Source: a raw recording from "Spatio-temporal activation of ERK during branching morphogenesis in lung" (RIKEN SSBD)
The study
Embryonic mouse lungs expressing the cytoplasmic ERK FRET biosensor hyBRET-ERK-NES are imaged by two-photon microscopy, either as intact lobes or as mesenchyme-free epithelium in Matrigel with FGF1, FGF7 or the MEK inhibitor PD0325901.

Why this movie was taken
It is the intact-lobe recording with no treatment listed, showing the distal region of an explant (E12.5, inferred from the paper), epithelium with surrounding mesenchyme. Left: YFP (FRET) emission in grey; nuclei are unlabelled and look dark. Right: same field, YFP/CFP ratio, blue (0.77, low ERK activity) through green to red (1.43, high), brightness following fluorescence. Saturated pixels are grey; colour in dim areas or debris is unreliable. The apical side of the epithelium faces the lumen. One fixed plane, 1.060 µm/pixel, 188 frames 5 min apart (7 min between frames 45 and 46), 0 to 937 min. Frames 21, 33, 53, 54, 83, 104, 117, 127 and 131 are black (file unavailable). The ratio is smoothed, contrast fixed, and images not registered, so tissue can drift; dimming can reflect depth or focus drift. Ratios are not comparable between movies.

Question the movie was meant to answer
How is ERK activity distributed across the epithelium and mesenchyme of a cultured lobe, and does that distribution change over time as the tissue changes shape?

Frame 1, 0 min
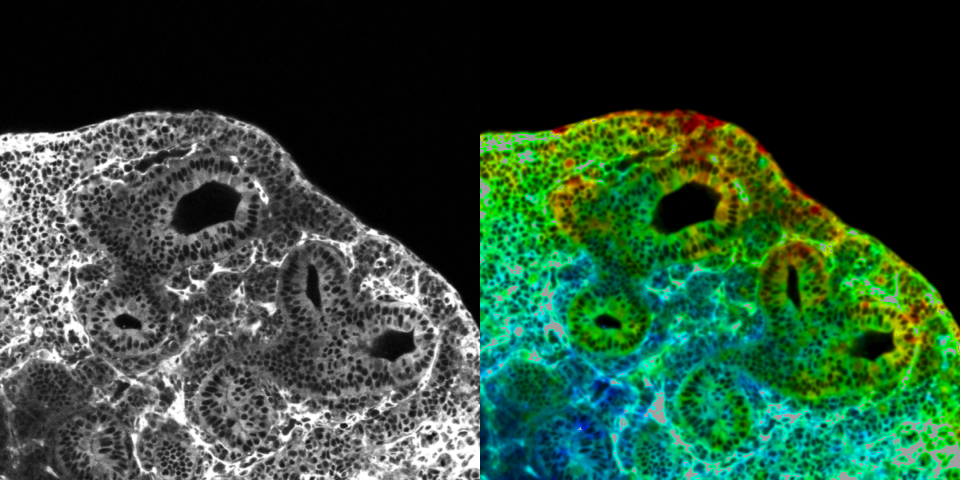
The distal edge of an embryonic mouse lung lobe is building its airway tree, with epithelial tubes growing and branching inside a loose mesenchyme wrapped by thin mesothelium. In other work, FGF10 from distal mesenchyme activates FGFR2b, and hence ERK, in epithelial tips, while FGF9 from epithelium and mesothelium signals to mesenchyme. The biosensor stays in the cytoplasm and raises its YFP/CFP ratio when ERK phosphorylates it, so the recording can show whether ERK activity follows tissue position and changing shape.

At the start, the plane cuts several tubes. Elongated, crowded nuclei line a wide lumen near the lobe surface, and a neighbouring epithelium with two lumens appears to be a branched bud. Deeper profiles have narrow lumens or none in this plane. Flattened cells cover the lobe, and strongly fluorescent strands thread the mesenchyme, possibly vessels.

ERK activity is already patterned: it is highest in the mesothelium and underlying mesenchyme and in epithelium at the tips nearest the surface, intermediate in tubes a little deeper, and lowest in much of the interior mesenchyme and in the deepest tubes. Even within one tube, the surface-facing wall tends to be more active, although the upper tube's rounded inner end is also high, so distance from the surface is not the whole rule. This fits distal FGF signalling, though no ligand is imaged, and optical differences could contribute to the broad gradient.

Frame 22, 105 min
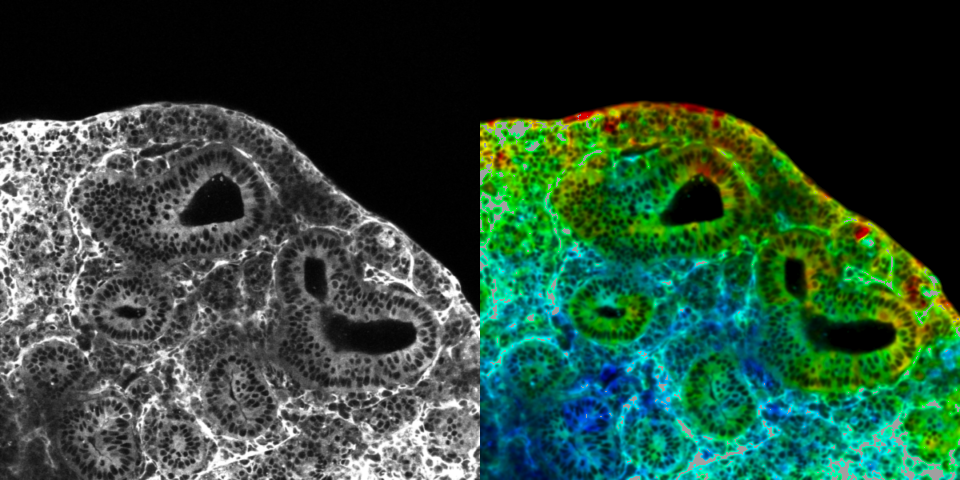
The branched bud now shows one long lumen in its distal arm, reaching toward its sister branch. Cells that were cut en face at the start have given way to a channel lined by tall, radially arranged epithelium, opening mostly between 50 and 90 min. This is probably mainly the tissue shifting through the fixed plane: the large upper tube loses its narrow connection toward the deeper tube over the same period, and a new epithelial profile appears deep at the lobe edge. Luminal fluid may add some opening, but the upper lumen does not widen, so general inflation is unlikely.

The surface-to-interior ERK pattern persists. In the bud, the curved distal wall stays more active than the wall nearer the junction, which supports tip-biased signalling. The broad high-ERK patch over the upper tube becomes patchier, leaving scattered highly active cells in the mesothelium and just beneath it. The epithelium at that tube's inner end also falls from high to intermediate activity, though the changing section could contribute.

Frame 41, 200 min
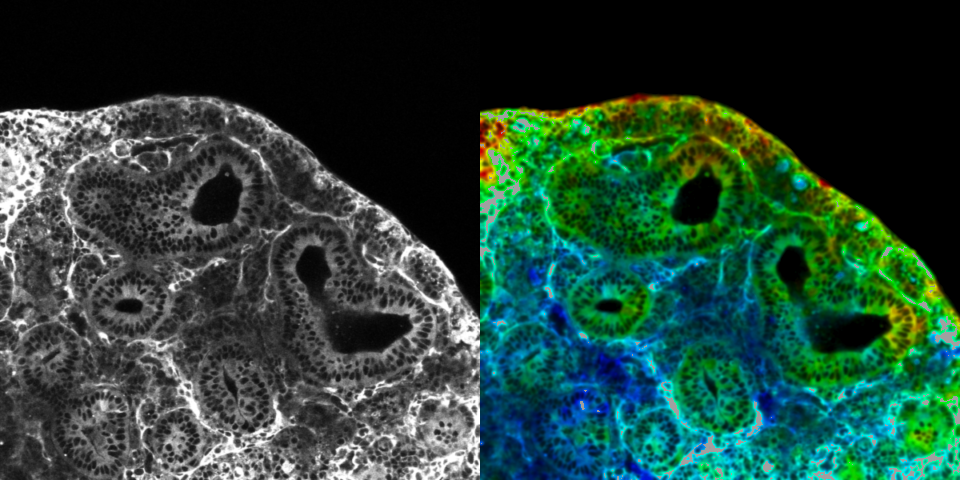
The bud's two arms now share one lumen in this plane: the separate cavities join between about 120 and 135 min at the bend and stay linked, though the link is dimmer by 200 min. They were probably already continuous above or below, so this shows two branches of one tube rather than new lumen fusion. The deep central tube also opens from a slit into a narrow cavity. Meanwhile the upper lumen becomes taller and narrower, which again favours a shifting section or local reshaping over general inflation.

ERK activity falls to intermediate in most of the upper tube's epithelium, mainly from 135 to 170 min, and in the bud's stalk-side walls. It falls much less in the bud's surface-facing tip and in a small patch of the upper tube's outer wall, so activity is increasingly confined to tips. The ratio also slips slightly at every depth of the lobe, from surface band to interior mesenchyme, while scattered mesothelial and subjacent cells remain high. The small lobe-wide part could be bleaching, focus drift or fading growth-factor signalling; the larger loss in flanks and stalk needs something more local, either weaker signalling there or a changed section.

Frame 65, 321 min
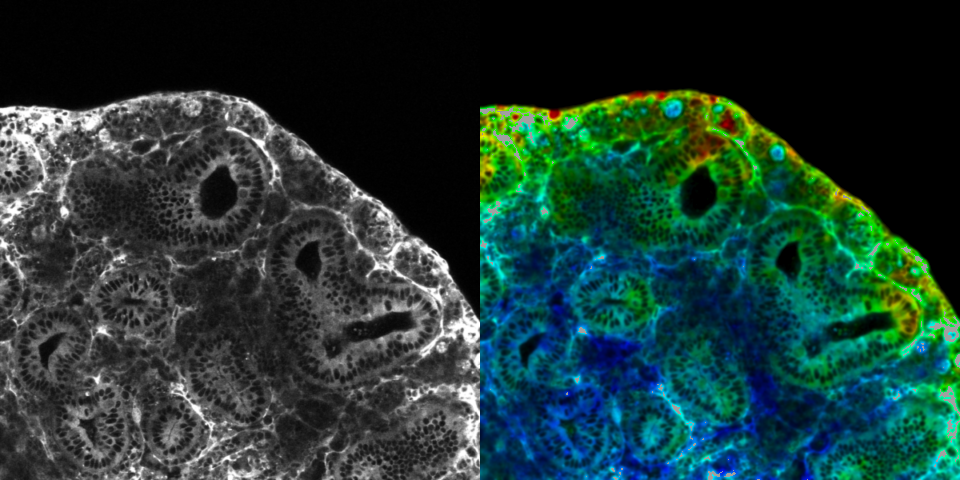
ERK activity is becoming more sharply confined to tips. In the bud's distal arm, a cap of tall epithelial cells facing the lobe surface stays highly active, while the flanks and stalk fall from intermediate to low-intermediate, mostly by 281 min. Deep tubes that began at intermediate activity fall too, towards the level of the interior mesenchyme. A uniform loss of sensor signal would not spare that cap. The upper tube's outer wall also keeps a highly active patch of epithelium next to the slightly pointed end of its lumen, and clusters of mesenchyme between it and the mesothelium, and beside the bud's tip, are active as well, fitting a local distal FGF environment. The bud's cap is strongly curved, and in isolated lung epithelium ERK activity rises with curvature (PMC11364422), so position and shape remain entangled here.

The bud's shared lumen separates again between 220 and 241 min, when the distal cavity abruptly becomes slit-like and packed cells replace the bend. The deep central lumen closes, another deep tube opens to the left, and a large epithelial patch enters en face near the lower edge. These mixed changes favour tissue shifting through the plane over lumen collapse, and could contribute to the stalk's ERK decline. Interior mesenchyme remains least active.

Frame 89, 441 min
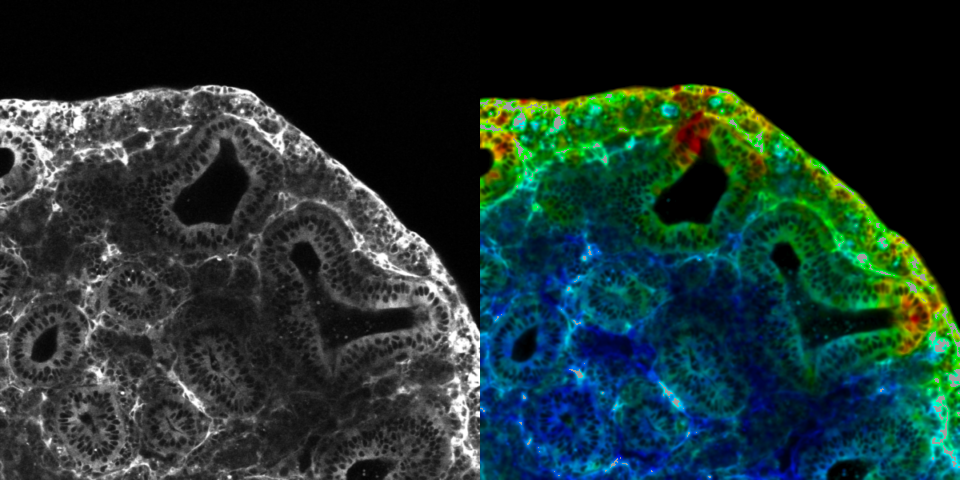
The upper tube now has a clear ERK-active tip. Its lumen nearly triples in sectional area between 321 and 441 min, and between about 361 and 401 min it extends a narrow point toward the lobe surface. The highly active cells on one side of that point form a compact, brightening patch of tall epithelium. A weaker patch on the opposite shoulder becomes distinct from about 340 to 360 min, while the inner wall stays lower.

The bud keeps its active distal cap although its two cavities rejoin between about 381 and 421 min, so the cap does not depend on which section of lumen is visible. Lumens also open in the tube at the lobe's left margin, whose wall is highly active, and in the patch near the lower edge, but deep tubes do not widen together. Shifting through the plane probably dominates, with local growth or fluid possible. The deep tubes lose a little more activity and interior mesenchyme remains low, so the surface-to-interior contrast widens again as the tips brighten.

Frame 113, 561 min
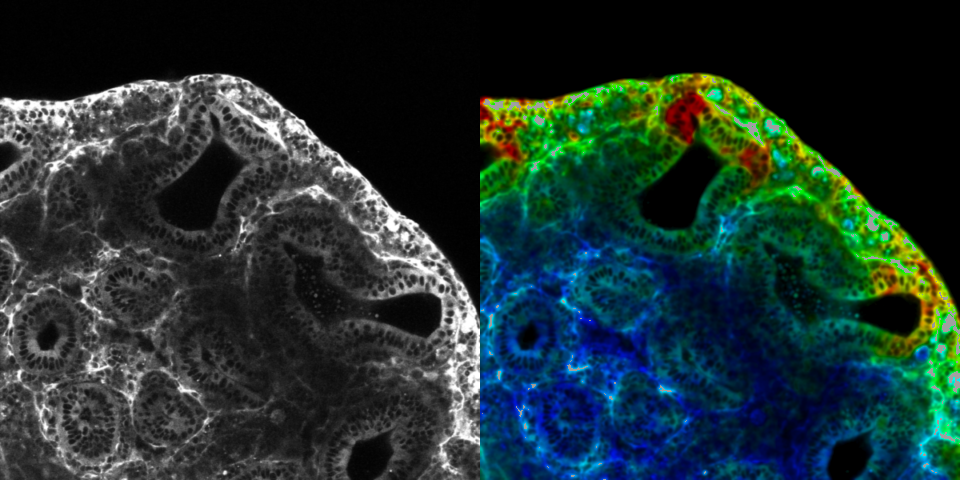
The bud's distal arm is becoming a bulb-shaped tip. From about 481 min its lumen widens and ends more bluntly, behind a narrower neck, while the crowded end wall becomes closer to a single row of cells beneath the mesothelium. Fluid pressure or tip growth could stretch this wall, but the plane is probably also moving from a grazing cut toward the tip's middle, since the proximal cavity dims and deep tubes narrow.

ERK activity stays high here but changes shape: the compact cap spreads along the upper flank into a crescent around the blunt end, with only a slightly lower peak, strongest toward its upper corner. That fits a link between curvature and ERK activity, seen in isolated lung epithelium (PMC11364422), and the proposed feedback in which ERK-driven actin assembly then limits curvature, though nothing here tests cause.

The upper tube now has two ERK-active patches. The weaker shoulder patch strengthens by about 481 min and persists, with less active epithelium between it and the pointed tip, possibly an early stage of branching. The tip now lies close under the mesothelium, with less mesenchyme between them in this plane than early in the recording. The inner wall declines further.

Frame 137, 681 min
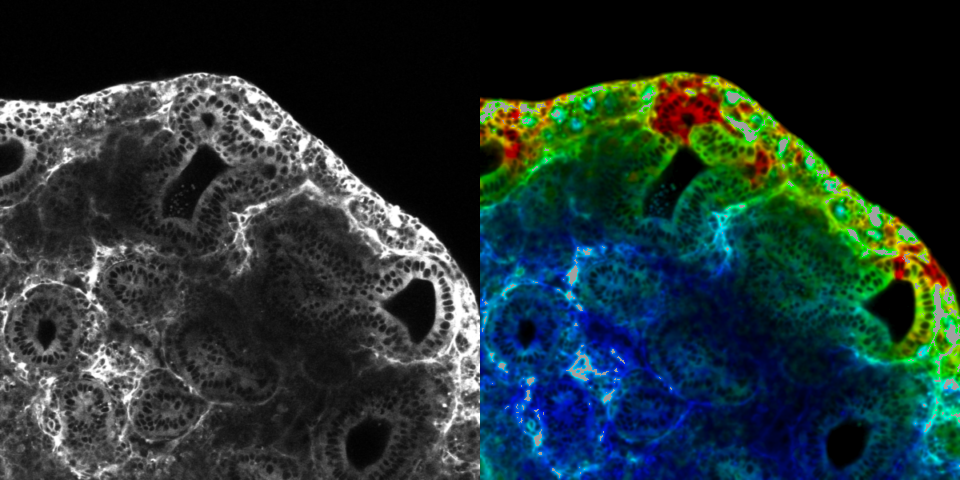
The upper tube now shows a bud at its point and the start of another at its shoulder. The narrow lumen at the point pinches at about 641 min and by 661 to 681 min is a separate round cavity, ringed by tall epithelium just under the mesothelium. From about 661 to 666 min a second small cavity appears inside the shoulder, beside the ERK-active patch there, in line with a corner of the main lumen. Both cavities are probably joined to the main lumen above or below. The section is probably shifting, since the main lumen also narrows and the bud's proximal cavity dims into packed cells, so these cavities may be revealed rather than newly formed.

High ERK activity, previously on one side of the point, spans both sides from about 601 to 621 min and then caps the small cavity. The shoulder patch persists but shrinks, with intermediate-activity epithelium between, so two separate active sites remain. A cavity at each of them strengthens the case for branching.

In the bud's distal arm, the lumen broadens toward a flatter end wall while the ERK crescent fades to intermediate from about 621 min. High activity remains at the upper corner and in adjoining surface tissue. This fits weaker activation where curvature relaxes, but the changing section or local FGF could also explain it.

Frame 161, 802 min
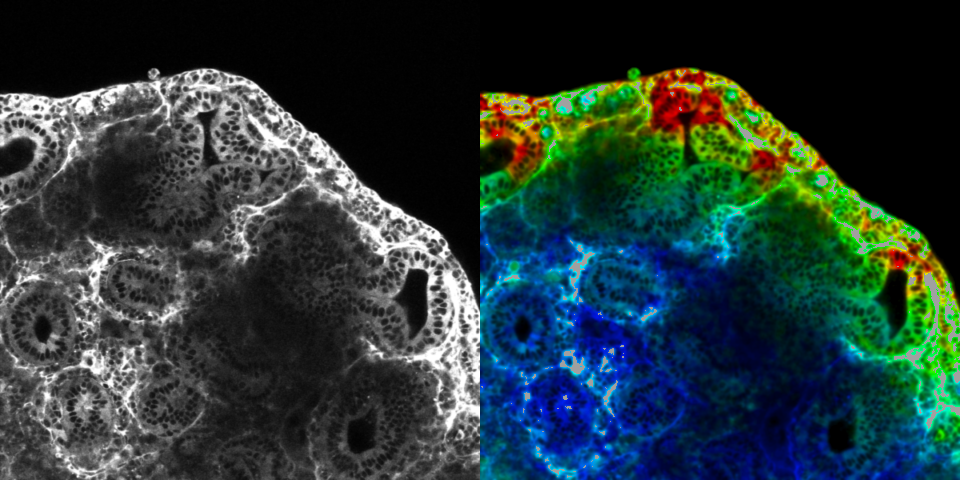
The upper tube's two outpocketings become clearer, each with its own cavity and an ERK-active outer end. The pointed bud's round cavity rejoins the main lumen between about 696 and 711 min, confirming that the two were continuous. By 757 to 802 min its channel is long and narrow and spreads into a T beneath the active cap, perhaps a tip starting to flatten or split. The shoulder cavity sharpens into a three-cornered lumen from about 706 min, and for some 30 min a thin seam, probably where apical faces meet, runs from it to a drawn-out corner of the main lumen, so it is probably a side branch of the same tube. The persistent active patch sits on its surface-facing side, with less active epithelium separating it from the cap. Packed epithelium replaces the main lumen's inner part, so the moving plane may be revealing these shapes rather than catching them form.

In the left-margin tube, high ERK activity extends into a crescent of tall cells. The bud's distal lumen narrows, and ERK activity shifts within that tip: the lower end wall falls toward low-intermediate while the upper corner strengthens. This redistribution within one tip, with activity persisting or spreading at others, argues against lobe-wide loss of growth-factor signalling.

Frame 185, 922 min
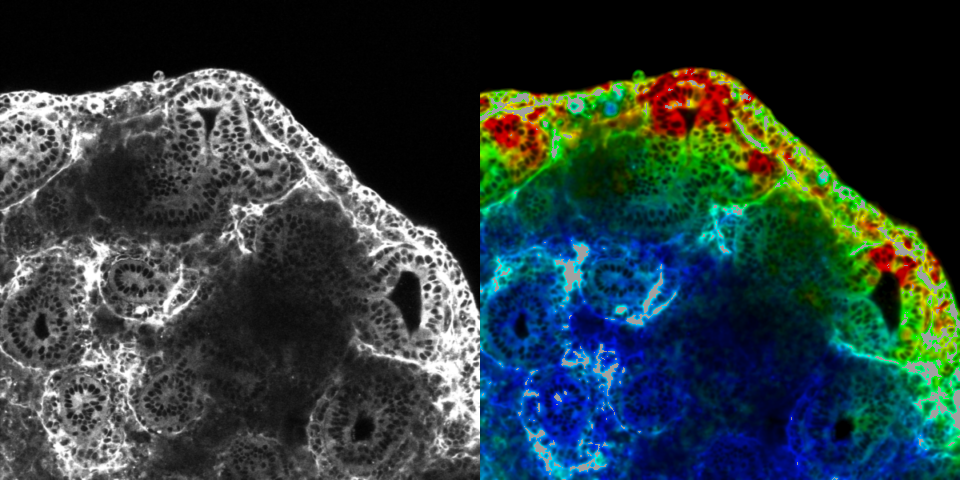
The upper tube keeps both ERK-active outer ends while the section through them changes. The T-shaped lumen becomes a flat-topped funnel by about 872 to 882 min, and high activity spreads down both flanks of this cap, fitting a flattening or splitting tip, though no cleft has formed. The roof between the flanks looks less active, but saturated signal there makes that unreliable. The shoulder's cavity narrows to a slit, opens to three corners again near 875 min and is a small arch by 922 min; its active patch persists.

In the bud, the upper-corner patch enlarges from about 842 min and takes in epithelium beside the lumen. In the middle of the end wall, two neighbouring cells lose their dark nuclei at about 887 to 892 min, show the highest ratios, and regain small nuclei by about 912 to 927 min. They are very probably dividing: the cytoplasmic sensor fills the cell when the nuclear envelope opens. CDK1 may phosphorylate ERK sensors at mitotic entry, since such signals survive MEK inhibition in zebrafish (PMC6337290), so this brief peak need not be ERK. The end wall between them and the corner returns to intermediate by 922 min, while the corner stays high.

The left-margin lumen abruptly gives way to packed, active epithelium between 882 and 902 min, while the lower deep lumen shrinks. The plane is probably still moving, but deep tubes stay low throughout.

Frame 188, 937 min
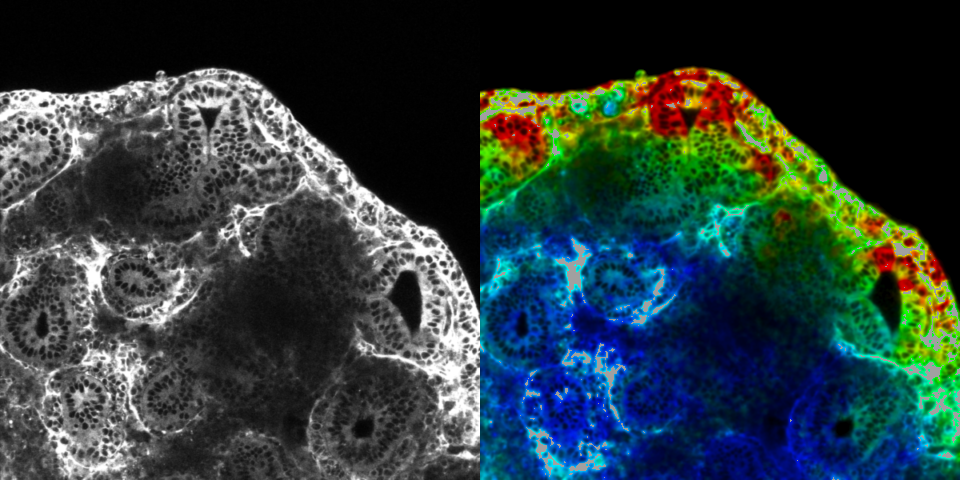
ERK activity holds its pattern over these last 15 minutes, so tip activation is sustained rather than rapidly switching across whole tips. The upper tube's cap still flanks its funnel-shaped lumen without a cleft. The shoulder patch narrows slightly, and the bud's upper-corner activity extends a little along the surface tissue, both too briefly to call trends. A small high-ratio spot in the dim epithelium below the shoulder appears mainly in the last frame and is not reliable.

In the bud, a rounded cell without a dark nucleus sits against the lumen at 922 min and is no longer distinct by 927 min. It is probably an apical mitosis, though it may simply have left the plane.

Over the whole recording, the surface-to-interior contrast widens in two steps. Activity first falls in flanks, deep tubes and, more mildly, the surface layer until about 280 to 360 min, leaving isolated active tips. It then rises in the upper tube's tip, the left-margin tube and parts of the mesenchyme beneath the surface, so more tissue is highly active at the end than at the start, while deep tubes and interior mesenchyme keep sinking slowly and level off. Curvature, distal growth factors and the moving section remain entangled, so cause is unresolved.

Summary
The lobe's epithelial tubes lie in mesenchyme beneath mesothelium. In other work, distal FGF10 activates epithelial ERK through FGFR2b, and ERK activity in isolated lung epithelium rises with curvature (PMC11364422). At 0 min ERK activity is already graded: high in the mesothelium, underlying mesenchyme and surface-facing epithelium, intermediate in somewhat deeper tubes, and low in the deepest tubes and much of the interior mesenchyme. By 200-321 min activity falls in tube flanks, stalks and deep tubes, and slightly at the surface, but persists in the bud's distal cap. From about 361-401 min the upper tube points toward the surface, with a strongly active patch beside the point. A second patch on its shoulder strengthens by 481 min, and a small cavity appears there from about 661 min; both outer ends stay active to 937 min. The bud's cap spreads into a crescent by 561 min and weakens in its end wall from about 621 min, while its upper corner stays active and strengthens from about 701 min. From about 360 min parts of the mesenchyme beneath the surface regain activity, so the final gradient is steeper than the first. Lumens repeatedly join, separate and disappear, mostly because tissue probably shifts through the fixed plane; the lobe also drifts some 40 µm within it. Deep tubes remain low late in the recording.

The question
Partly answered. The distribution is clear: ERK activity is high in surface-facing epithelial tips and in many mesothelial and subjacent cells, and low in deep tubes and interior mesenchyme. It changes in two steps: the broad early pattern shrinks to tips by about 280-360 min, then high activity expands again near the surface, so that about 7% of measurable tissue has a very high ratio at the end against 2% at the start and under 1% at 281 min. Sites of activity also change with local shape: the upper tube gains two active ends, while the bud's activity moves from cap to crescent to corner. Whether shape drives these changes is unresolved, because section, curvature and distance from the surface change together and no ligand is imaged. Dimming alone does not explain the interior decline, which is present at matched brightness (ratio about 1.00 to 0.86); bleaching or depth-dependent optics may contribute, but cannot readily explain patches that strengthen. In the companion recording of isolated epithelium, a MEK inhibitor lowers the ratio promptly and it does not fall further over the next three hours, which supports the ratio as an ERK readout, though imaging conditions may differ.

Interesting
1. The upper tube's two active patches, separated by less active epithelium, persist from about 481 min, some three hours before the shoulder cavity becomes visible at about 661 min. They could mark future branches. Moderately sure of the patches, unsure they predict branching, since the plane moves. Test with registered 3D imaging and local optogenetic ERK activation or inhibition.

2. Scattered rounded, often granular cells with low ratios sit among more active cells beneath the surface, most evident from about 185 min. They could be another cell type, dying cells or cells outside FGF signalling. Fairly sure of the contrast, unsure of identity; later saturation nearby calls for caution. Test with lineage and death markers, phospho-ERK staining and a non-phosphorylatable sensor.

3. The bud's active region becomes lopsided, strengthening at one corner as the rest of its end wall weakens. This could reflect a local ligand source or a new outgrowth, or only a tilted section. Low confidence. Test with Fgf10 reporter imaging in 3D and an FGF10-soaked bead.

4. Two neighbouring cells in the bud's end wall reach the top of the ratio scale for about 20 min while their nuclei are missing (887-912 min). Very probably mitosis, where CDK1 may phosphorylate the sensor (PMC6337290), so isolated high-ratio cells should not all be read as ERK. Test with a nuclear marker and a MEK inhibitor.

